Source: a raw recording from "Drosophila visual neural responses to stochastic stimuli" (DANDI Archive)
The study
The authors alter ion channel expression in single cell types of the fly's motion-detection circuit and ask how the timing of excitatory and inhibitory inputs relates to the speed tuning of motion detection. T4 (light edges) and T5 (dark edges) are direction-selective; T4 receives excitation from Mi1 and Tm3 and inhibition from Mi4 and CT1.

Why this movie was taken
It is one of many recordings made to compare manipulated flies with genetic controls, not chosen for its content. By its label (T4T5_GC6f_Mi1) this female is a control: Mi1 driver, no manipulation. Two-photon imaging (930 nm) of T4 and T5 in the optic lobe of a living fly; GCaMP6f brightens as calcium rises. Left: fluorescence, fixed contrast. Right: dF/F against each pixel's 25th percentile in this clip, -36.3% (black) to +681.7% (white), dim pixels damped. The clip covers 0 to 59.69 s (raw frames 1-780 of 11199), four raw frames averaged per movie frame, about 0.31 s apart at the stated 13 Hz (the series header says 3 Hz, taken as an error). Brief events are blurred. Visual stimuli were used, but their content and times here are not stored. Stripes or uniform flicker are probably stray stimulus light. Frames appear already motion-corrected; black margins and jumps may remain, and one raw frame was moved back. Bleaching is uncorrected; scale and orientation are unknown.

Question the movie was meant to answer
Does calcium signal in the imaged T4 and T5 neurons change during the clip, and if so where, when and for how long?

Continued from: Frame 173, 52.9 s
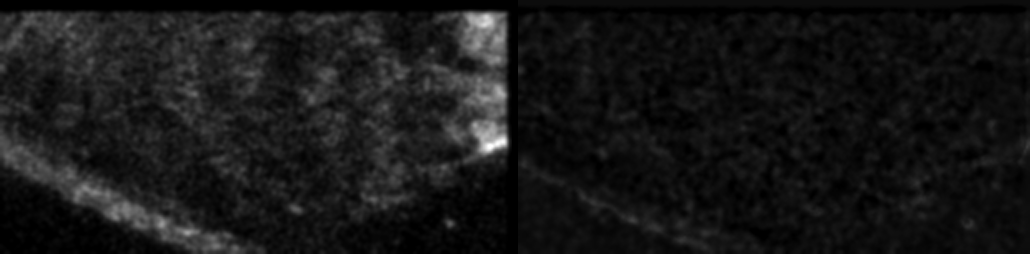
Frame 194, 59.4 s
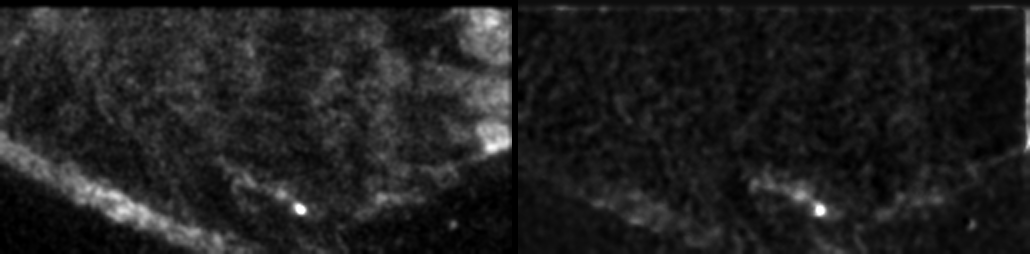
T4 and T5 rest until about 57 s and then begin a new response near the free margin. From about 57.2 s the dendrite sheet rises to roughly 25% above its resting level, and from 57.5 s a pair of second-layer boutons shows weakly and fades by 58.5 s. At 59.1 s a beaded process ending in an intense punctum lights up beside them and is still bright at 59.4 s. The punctum reaches nearly four times its resting brightness. It was faintly visible in the same place through the quiet period, and it flared at 11.1 s, so this is an existing terminal or varicosity filling with calcium. The beads are probably boutons of the same or neighbouring cells.

The fourth layer's margin also lights weakly, and a fine axon emerges in the chiasm as the dendrite sheet climbs further.

The cell bodies keep their brightness and shape and the background is little changed, so movement adds little. A response that starts at the margin resembles the beginning of the 10 to 13 s sweep.

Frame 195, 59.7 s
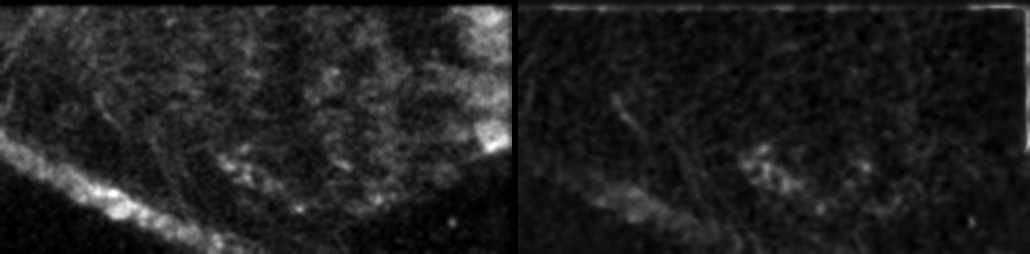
The T4/T5 response moves off the free margin as the clip ends. The intense punctum falls within one 0.3 s step but keeps about a quarter of its added signal in the same place, a fast decay that GCaMP6f in a small terminal can still allow. Beside it the beaded process gives way to a wider group of second-layer boutons around small dark gaps, placed farther from the margin, and two faint puncta appear in the third layer. The beads need not have rearranged: the next cells along the map have probably switched on as the first ones dim.

The axon in the chiasm sharpens, fine parallel axons emerge beside it, and the dendrite sheet climbs to about 70% above rest. Dendrites, axons and terminals rising together repeat the opening of the 10 to 13 s response. The cell bodies remain unchanged, so a new slice through the tissue is not needed.

The response is still growing at the last frame, so its extent and duration cannot be judged from this clip.

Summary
From other work, T4 and T5 compute the direction of light and dark edges, and their axons run through the second optic chiasm to four direction layers of the lobula plate (PMC6361130, PMC6797552). In this control fly they respond repeatedly. Between quiet periods, clearest at 20.3, 32.3, 41.2 to 45.2 and 52.9 to 56.9 s, bright axons, terminals and often a sheet of dendrites switch on in turn, so activity sweeps along the lobula plate. Sweeps run away from the free margin at 9.2 to 12.9 and 21.5 to 25.2 s, and toward it at 33.5 to 35.4 and, less cleanly, 46.2 to 47.4 s. A new one starts at the margin by 59.1 s. Changing shapes are probably different neurites taking turns: cell bodies and background stay almost constant during most of these events. The brain truly moved at about 2 to 7 s, slightly near 13 s, at 29.2 to 30.8 s and briefly at 33.8 s, and those changes should not be read as calcium.

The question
Yes, calcium signal changes, locally and in sequence. The widest response peaks at 12.9 s in all four layers, with third-layer terminals raised until about 16.3 s. The strongest rise in the dendrite sheet, about 2.3-fold, comes at 34.2 s, and one fourth-layer bead stays raised from 34.8 to about 41 s. Smaller responses occur at 21.5 to 25.5 and 46.2 to 48.3 s, each followed by a slow dendritic rise (25.2 to about 32 s and 47.4 to about 52 s). Signal also fades at 0 to 0.6 s and rises from 57.2 s to the end. Much of the neuropil is at rest at any one moment. Two other Mi1 control flies sweep the same way at about 11 to 13, 33 to 35 and 59 s, and one does so at 23 to 25 and 46 s, so a shared visual stimulus is the likely cause. A third control, from another genotype, did not show this timing. Stimulus times are not stored, so direction and speed in visual space cannot be read.

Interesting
1. Responses begin about every 12 s, two sweeps one way and then two the other. Light and dark edges moving in opposite directions could do this. I am fairly sure of the sweeps, unsure of the stimulus. The stimulus log would settle it.

2. The dendrite sheet leads or joins the 12 and 34 s sweeps but lags those at 24 and 47 s and then decays over seconds. The first kind may be T4 with dendrites in this sheet, the second T5 with dendrites outside the plane, but the slow rise is unexplained. Imaging T4-only and T5-only drivers with the same stimulus would test this.

3. Terminals ring a dark gap at several places (14.2, 24.3, 34.5, 35.4 s). They may surround a branch of a lobula plate tangential cell or a glial process. The rings are moderately convincing; their cause is a guess. Membrane markers or comparison with electron microscopy would tell.

